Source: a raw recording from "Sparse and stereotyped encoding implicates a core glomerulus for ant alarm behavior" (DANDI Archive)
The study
The authors image odour-evoked calcium signals in the antennal lobe, the brain's first smell centre, of living clonal raider ants (Ooceraea biroi), and ask how alarm pheromones are represented across glomeruli and how alike this is between individuals.

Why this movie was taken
It is one of many recordings, each with one odour (alarm pheromone, general odorant or paraffin oil control); this one belongs to the general odorant set. A 60-day-old female worker (ObirOrco-QF2, 15xQUAS-GCaMP6s, ie1-DsRed) received 48% ethanol from 2.3 to 7.3 s. GCaMP6s in olfactory sensory neuron axons brightens as calcium rises. Right antennal lobe, two-photon; up is lateral, right is anterior, though the picture may be rotated or mirrored. Left panel: fluorescence, dim planes brightened. Right panel: rise over the first two volumes, black 0% or less to white +150%; falls are not shown. Each frame is a maximum projection of 8 of 33 planes (35-140 µm deep, 15 µm apart), so depth is lost. 40 frames, about 1.2 s apart, 0-47.18 s; 0.385 µm per pixel. Sideways shifts were cancelled, but movement or depth drift can cause speckle, patches or bright edges; bleaching is uncorrected. It was not selected for what it shows.

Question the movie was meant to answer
Does fluorescence in the antennal lobe change around the ethanol stimulus, and if so where and when?

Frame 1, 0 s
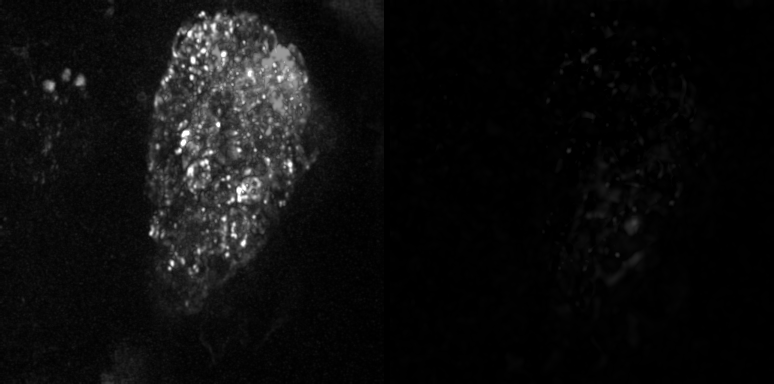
The antennal lobe is at rest, about two seconds before ethanol arrives, and its glomeruli show no organised response. Olfactory sensory neurons in the antenna send their axons here, where those carrying the same receptor typically converge on one glomerulus and contact projection neurons and local interneurons. Orco is the co-receptor that odorant receptors need, so the Orco driver puts GCaMP6s in this large class of sensory axons. The signal therefore reports calcium in the input terminals, not in the neurons downstream. In ants generally, the odorant receptor family is greatly expanded and glomeruli number in the hundreds; each odour is expected to excite only some of them.

Axons fill the oval lobe, and rounded outlines among them are probably glomeruli, with terminals concentrated at their rims. The bright puncta may be axon bundles, swellings or indicator aggregates, so resting brightness cannot be read as activity. A flat, bright patch near one edge looks clipped, and any rise there could be hidden.

The change map is nearly black, as it must be when this volume helps define the baseline. Its faint central patches mean slight differences from the next volume, from spontaneous firing, noise or movement. Ethanol will test which axons, if any, raise calcium.

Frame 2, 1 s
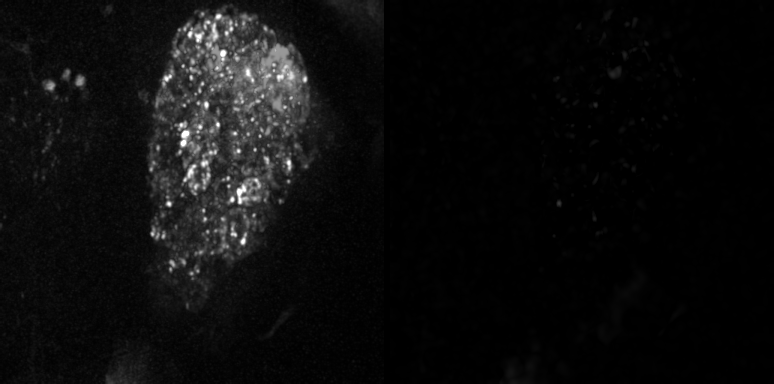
The lobe is still in its pre-odour state, about a second before ethanol, and no glomerulus has raised its calcium in an organised way. The broad central patches on the earlier change map are gone, leaving scattered specks and a small faint cluster in the lateral half. Because these two volumes together set the baseline, this means the central axons were slightly brighter in the first volume, not that a response has ended.

The brain shifts clearly between these volumes, most of all toward the medial end. The rim-bright glomeruli keep their places, but many puncta between them fade or appear, and thin processes outside the lobe change shape. Calcium alone would not reshape a fibre, so different axon swellings have probably moved into the sampled planes. The baseline therefore averages two positions of the brain, which makes weak rises harder to trust. Spontaneous firing could add to the flicker, but cannot be separated from movement here. A convincing ethanol response should fill a glomerulus-sized area and last several volumes.

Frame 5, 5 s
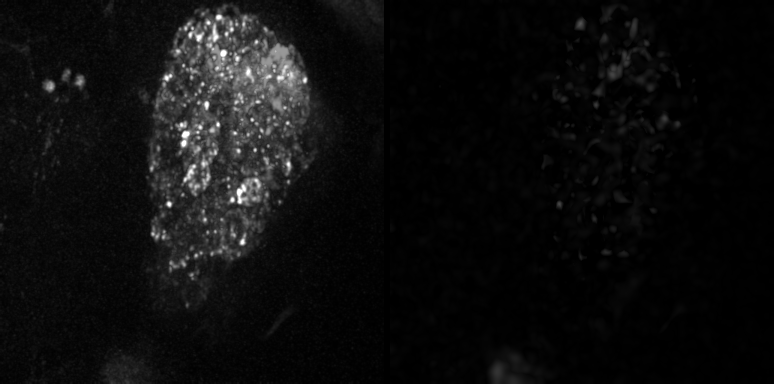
Ethanol has been on for about 2.5 s, and the sensory axons show at most a weak, scattered rise, with no glomerulus clearly switched on. The volume at odour onset and the next one look almost like rest. Then, at 5 s, many small specks and short arcs brighten faintly across the lobe, most densely in its lateral half.

A small cluster there is the best candidate for a real response, since it persists and strengthens. However, it was already faintly raised at 1 s, before ethanol, so its start cannot be credited to the odour.

Tissue movement probably explains much of the rest. The arcs resemble shifted edges, a glomerulus-like profile at the lobe's medial tip now shows as a clearer ring, and tissue outside the lobe has also brightened, beginning before the odour. Weak calcium entry into a few axons could be mixed in; a response should persist or grow over the next volumes while outlines stay stable.

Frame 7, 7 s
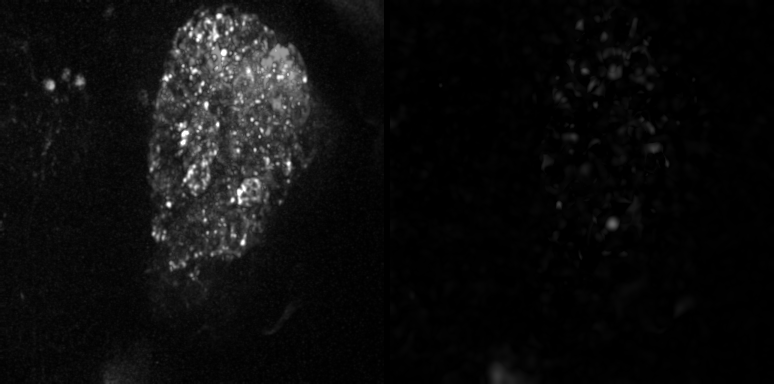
In the last moments of ethanol delivery, sensory terminals in one small part of the medial lobe probably raise their calcium, while most glomeruli stay near rest. A compact rise of about 50-60% appears at 6 s, about 4 s after nominal odour onset, and persists at 7 s. The delay need not mean weak drive. In closely matched recordings from this preparation, responses are typically not detected during the first five volumes (PMC11265976), and strong pheromone responses in two other ants of this dataset begin at about 5-7 s. The spot is only about 4 µm across, though, against 10-13 µm for the rim-bright glomeruli, so it could be a few terminals or one axon swelling rather than a whole glomerulus.

A bright punctum in the lateral half also brightens from 6 s. It is separate from the lateral cluster, which stays raised without growing and was raised before the odour.

Resting fluorescence at the medial spot is dim, however, so a small shift in depth could also give a large percentage rise. Movement continues: the medial tip's ring fades and the fibre outside the lobe changes shape, although the large rim-bright glomeruli hold their outlines. Decay after odour offset would support the medial spot.

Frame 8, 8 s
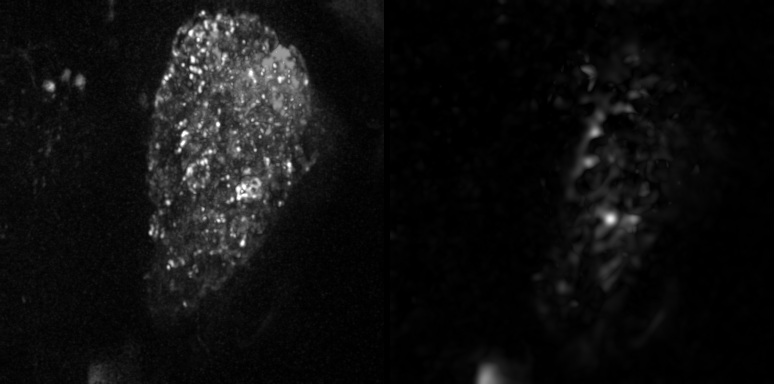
The brain probably shifts or deforms about a second after ethanol ends, and this dominates any odour response in the sensory axons. The lobe's medial end changes profile, its bright puncta giving way to a dimmer, longer taper. One rim-bright glomerulus loses definition, the fibre outside thins, and tissue beyond the lobe brightens further. The lobe now looks more like its first volume than like any since, so the brain has probably swung back toward that position. Ants in this preparation normally have their antennae strapped down (PMC11265976), but contraction of head muscles, mouthparts or gut could still displace the brain; whether ethanol provoked this is unknown.

The medial candidate can no longer be followed cleanly. The strongest rise there lies about 3.5 µm from the spot seen at 6-7 s and has a raised neighbour, so it is more likely adjacent tissue moved into view than stronger firing. At the original place the signal is about as high as at 7 s. Streaks around it and a new beaded band inside one long edge of the lobe also look like displaced axons and boundaries rather than whole glomeruli filling.

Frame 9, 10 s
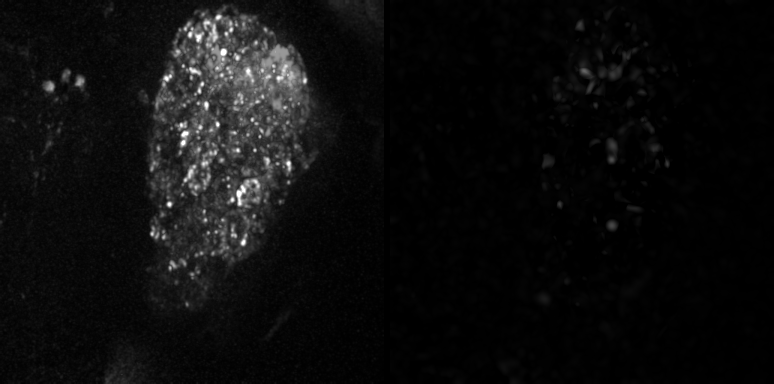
The brain largely springs back within one volume, about 2.4 s after ethanol ends, and most of the apparent activity disappears with it. The beaded band, the streaks and the rise in tissue beyond the lobe all collapse. At the same time the medial tip regains its rounded profile, a rim-bright glomerulus recovers its ring, and the fibre outside reappears. Tissue inside and outside the lobe losing its rise together points to reversed displacement rather than many axons clearing calcium at once.

Three small signals outlast the movement. The medial spot is back at its 6-7 s place, at about two thirds of its 7 s strength, which fits calcium beginning to decay in a few terminals. The lateral punctum that rose at 6 s is brighter still. In mid-lobe, two puncta about 6 µm apart are newly raised by 30-40%. They were hidden in the streaks at 8 s and absent before, although the tissue around them again looks much as it did before that jump. Odour-driven calcium in a few axon swellings is therefore possible, but the jump may also have left a small offset in depth. No whole glomerulus stands out as responding to ethanol.

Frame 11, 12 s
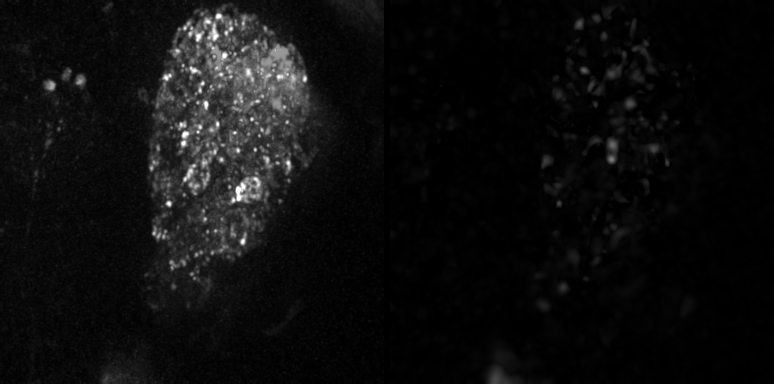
A pair of small mid-lobe swellings grows brighter over the 5 s after ethanol ends, while the medial terminals lose their extra signal. The pair climbs from about 35-40% at 10 s to roughly 55-65% by 12 s. In closely matched recordings from this preparation, odour responses are measured at their peak from about 10 s (PMC11265976), so this timing suits slow calcium build-up after a 5 s pulse. Each punctum is only 3-4 µm wide, however, and a depth offset left by the jump at 8 s could mimic part of the rise. The lateral punctum that rose at 6 s also stays bright.

The medial spot fades sharply at 11 s and is weak at 12 s. Most of that drop comes while the rim-bright glomeruli keep their shapes, so calcium being cleared from a few axons after firing stops is plausible, although a depth shift in dim tissue could erase the spot too.

Renewed movement probably explains the other rises: tissue beyond the medial end brightens from 11 s, then the outside fibre bends, the medial tip thins and specks multiply across the lobe. A broad mid-lobe patch at 11 s shrinks to a small spot by 12 s, so no whole glomerulus shows a sustained rise.

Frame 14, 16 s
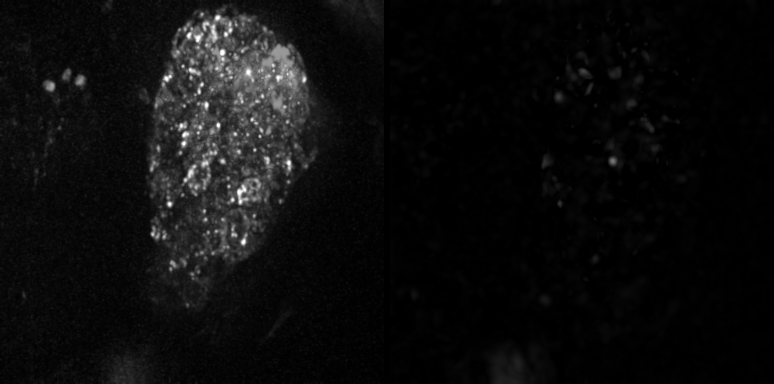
One mid-lobe swelling reaches its strongest signal 6-7 s after ethanol ends, while most sensory axons return closer to rest. The pair now separates. The lower member peaks at about 80% at 13-14 s and is slightly weaker at 16 s, whereas the upper fades to a small remnant. Their different time courses suggest separate axon swellings rather than one glomerulus. The lower one peaks when odour responses in this preparation usually do, so a small ethanol response is plausible, but one trial cannot separate it from spontaneous firing or a depth offset.

At 13 s the lateral half briefly fills with faint arcs, some curving around dark, rounded centres. Terminals at glomerular rims could produce such arcs, but they thin within one volume and are mostly gone by 16 s. That is short for a strong GCaMP6s signal, and shifted glomerular edges explain it better. Tissue beyond the medial end dims as the arcs appear and then partly brightens again, so the brain is probably deforming unevenly.

A loose patch on the lobe's posterior long edge is raised at 12-14 s and fades by 16 s. The medial end shows no strong renewed rise, so the earlier candidate has not recurred.

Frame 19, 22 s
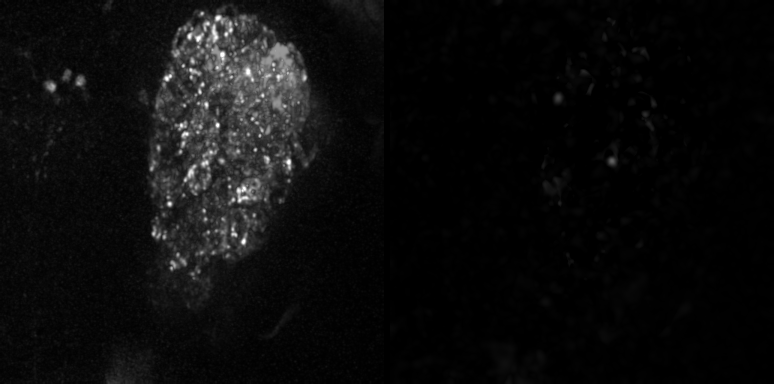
The lower mid-lobe swelling stays bright 9-15 s after ethanol ends, while nearly all other sensory axons sit near rest and the lateral flicker thins to a few arcs and one small spot. No broad or glomerulus-wide response develops, although falls below baseline would not show.

The swelling flickers between volumes but remains above half of its peak, and its upper neighbour returns only faintly. Persistence alone does not rule out ethanol: in other ants of this dataset, glomeruli answering a 5 s pheromone pulse also stay raised for 10 s or more. A lasting depth offset or ongoing firing would look much the same, however, and the flicker shows that movement contributes.

The loosely filled patch on the lobe's posterior long edge, first raised at 12-14 s, returns at 19 s and stays weakly raised at 22 s. Spontaneous firing in a few axons could cause it, but it returns just as a rim-bright glomerulus loses its ring and the outside fibre bends, so a depth shift is more likely. Tissue beyond the medial end brightens at 19 s too, then drops back at 21 s, which again suggests uneven deformation.

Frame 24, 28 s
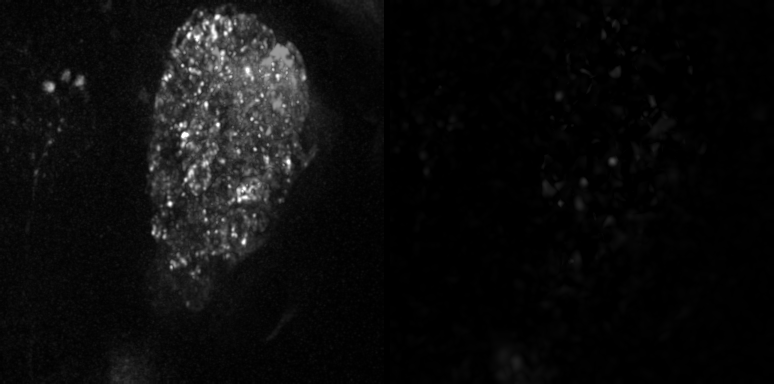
The sensory axons remain near rest 15-21 s after ethanol ends, while the brain probably drifts in depth again. By 27-28 s a beaded process outside the lobe, beside three rounded bright bodies, becomes traceable over a longer stretch, as the fibre beyond the medial end straightens and the rim-bright glomerulus there partly loses its ring. A process coming into the sampled planes explains these together better than calcium does. The small scattered patches across the lobe at 28 s, including a faint angular one at its edge, fit the same shift.

The lower mid-lobe spot is still strong at 24-25 s, briefly with a halo, then drops by about half at 27 s and recovers only partly at 28 s. Slow clearing of calcium after a response could give such a decline, but the sudden step comes as the tissue shifts, so movement out of the sampled planes is at least as likely.

Single-volume changes, such as a rounded lateral patch at 23 s and extra arcs at 25 s, have no clear link to the odour. The patch on the long edge stays weakly raised, waxing and waning, which favours a lasting depth offset.

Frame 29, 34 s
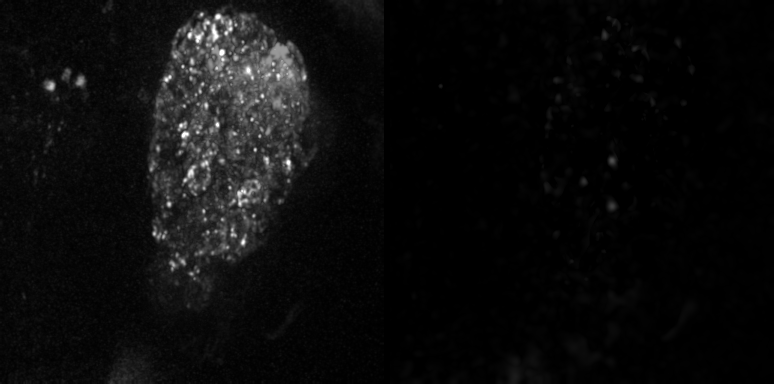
The sensory axons stay near rest 21-27 s after ethanol ends, while the brain appears to move back and forth between similar positions. At 29 s the beaded process outside the lobe fades, the fibre beyond the medial end blurs and broadens, and the nearby rim-bright glomerulus regains its ring. By 33 s much of this reverses, then partly switches back at 34 s. This return suggests repeated displacement rather than one-way drift, perhaps from muscle or gut movement. The patch on the lobe's long edge thins to arcs, as expected of a shifting boundary.

Two small spots rise late. One, at the rim of the rim-bright glomerulus farther from the medial end, is strongest at 29-30 s. The other appears at 30 s in dim tissue between the two rim-bright glomeruli and is strongest at 34 s. Spontaneous calcium entry into axon swellings is possible, though a small offset in dim tissue could also do this. Rises beginning more than 20 s after the odour show that compact spots need not mean an odour response, which is a caution for the earlier candidates too. The lower mid-lobe spot remains at about half of its peak.

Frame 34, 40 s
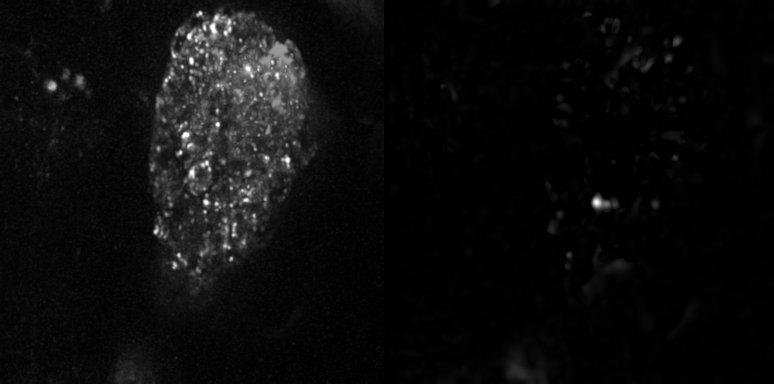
The brain probably moves to a new depth 28-33 s after ethanol ends, carrying different axon swellings into the sampled planes. From 38 s, the rim-bright glomerulus nearest the medial end loses its ring and breaks into separate puncta by 40 s, while the other one sharpens into a clearer ring. Over the same volumes the medial tip narrows, and by 40 s the fibre beyond it fades and the beaded process outside disperses.

The strongest compact rise here grows stepwise from 38 s, beside the spot that first rose at 30 s. It matches a punctum newly visible just below the sharpened glomerulus. Calcium entering that swelling is possible, but its growth alongside the reshaping favours movement, and weakens my suggestion of spontaneous firing for the older spot.

The lateral half's streaks and arcs multiply, and a diffuse patch appears at the medial end at 40 s. None fills a stable glomerulus, so this gives no evidence of a late ethanol response.

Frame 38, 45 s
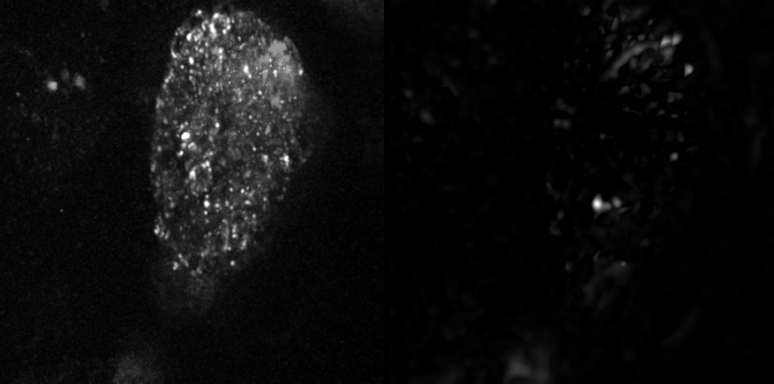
The brain shifts again 34-38 s after ethanol ends, and the sensory axons still show no glomerulus-wide response. At 41-42 s the tissue partly settles: the diffuse medial patch disappears and the lateral arcs fade. At 44 s a long curved band rises in the lateral half along the clipped patch, and by 45 s specks surround it and spread along the lobe's edge. In that volume the edge pulls inward, the sharpened glomerulus has lost its clear ring, the fibre outside dims and the medial patch returns. A band crossing several glomeruli while the outlines change fits a displaced boundary or axon bundle better than firing in one receptor class, though some calcium entry cannot be excluded.

The compact spot below that glomerulus stays strong throughout, and its neighbour becomes a separate spot. Holding steady while the medial patch comes and goes makes ongoing spontaneous calcium in these swellings somewhat more plausible than I allowed at 40 s, but a lasting depth offset fits equally well. Either way, so late a rise is hard to credit to ethanol.

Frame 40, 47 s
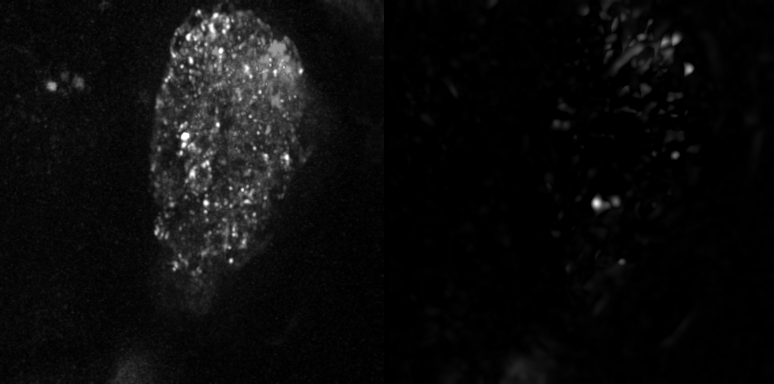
The sensory axons end the recording about 40 s after ethanol without any glomerulus-wide response, and the brain stays near the position it reached at 45 s. The medial patch weakens on the change map by 47 s, but the lobe's medial outline hardly changes, so only a slight relaxation is likely. The lateral band lasts, slightly shortened and weaker, and the compact spot with its neighbour barely changes. A new lasting depth explains these best. Sustained calcium in an axon bundle or a few swellings is also possible, but neither signal is tied to the odour.

Over the whole movie the lobe dims by roughly a fifth, from bleaching, drift or both, so small late falls cannot be read as inhibition.

The plausible ethanol responses are three small ones: the medial spot from 6 to 11 s, a lateral punctum that rose from 6 s, and the mid-lobe swellings that rose by 10 s and peaked at about 12-14 s, the lower one fading slowly. They begin when responses in this preparation usually do, but none fills a glomerulus and all overlap with movement. Ethanol may drive a few axons here; a larger response hidden by clipping or movement cannot be excluded.

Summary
Olfactory sensory neurons carry odour signals from the antenna into the antennal lobe, where axons sharing a receptor typically converge on one glomerulus. Here GCaMP6s reports calcium in those axons, not in the neurons they contact. Before ethanol (0-1 s) the lobe showed no organised activity, but the brain shifted between the two baseline volumes. During ethanol (2.3-7.3 s) most axons stayed near rest. Faint specks and arcs appeared in the lateral half at 5 s; a compact medial spot and a lateral punctum rose at 6-7 s. At 8 s the brain probably moved, because outlines inside and outside the lobe changed together; much of this reversed by 10 s. The medial spot was weak by 12 s. Two mid-lobe swellings rose by 10 s; the lower peaked at about 80% at 13-14 s and declined slowly, to about half by 27-34 s, without filling a glomerulus. From 38 s the brain probably shifted in depth: one rim-bright glomerulus lost its ring, while a compact spot and, from 44 s, a lateral band rose. Both lasted to 47 s, with no link to the odour.

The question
This movie answers the question partly. No sustained, glomerulus-wide rise follows ethanol. The plausible responses are small puncta 3-4 µm wide: the medial spot (6-11 s), a lateral punctum (from 6 s) and the mid-lobe pair (from about 10 s). Their timing fits this preparation, in which closely matched recordings take the first five volumes as baseline and measure peaks at about 10-16 s (PMC11265976); pheromone responses in two other ants of this dataset began at about 5-7 s. But the 8 s movement falls amid these onsets, similar spots arise at 28-38 s without odour, and bright puncta elsewhere fall by half as the tissue drifts. The strongest late changes (38-47 s) accompany reshaping and cannot be credited to ethanol. Clipping, gradual dimming and unshown decreases could hide responses. Repeated ethanol and paraffin oil trials would be needed; a response should recur in the same puncta.

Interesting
1. Two glomeruli have bright rims and dimmer centres (0-34 s). Sensory terminals may concentrate in the outer layer, as described in honeybees, leaving the core to other neurons. Moderately sure, though projection mixes depths. Finely spaced stacks with synaptic and projection-neuron labels would test this.

2. Three rounded bodies lie outside the lobe near a beaded process, traceable over a longer stretch at 28 s. Similar bright bodies lie outside the lobe in at least two other ants of this dataset, so they are probably regular features. Because sensory neuron somata sit in the antenna, these could be brain cells expressing the reporter, DsRed-bearing cells seen through bleed-through, or autofluorescent tissue. Low confidence in any identity, or that the process belongs to them. Anti-GFP staining, spectral imaging and driver-only controls would separate these.

3. The brain deforms repeatedly: between 0 and 1 s, before any odour, most strongly at 8 s, just after ethanol, and again at 38-45 s. The 8 s volume resembles the first one, as if the brain swung back. Head-muscle, mouthpart or gut movement could cause this. Since movement also occurs before ethanol, it need not be odour-driven. Fairly sure of movement, unsure of cause. Filming the ant during blank and ethanol trials, with a calcium-insensitive label for motion, would test this.

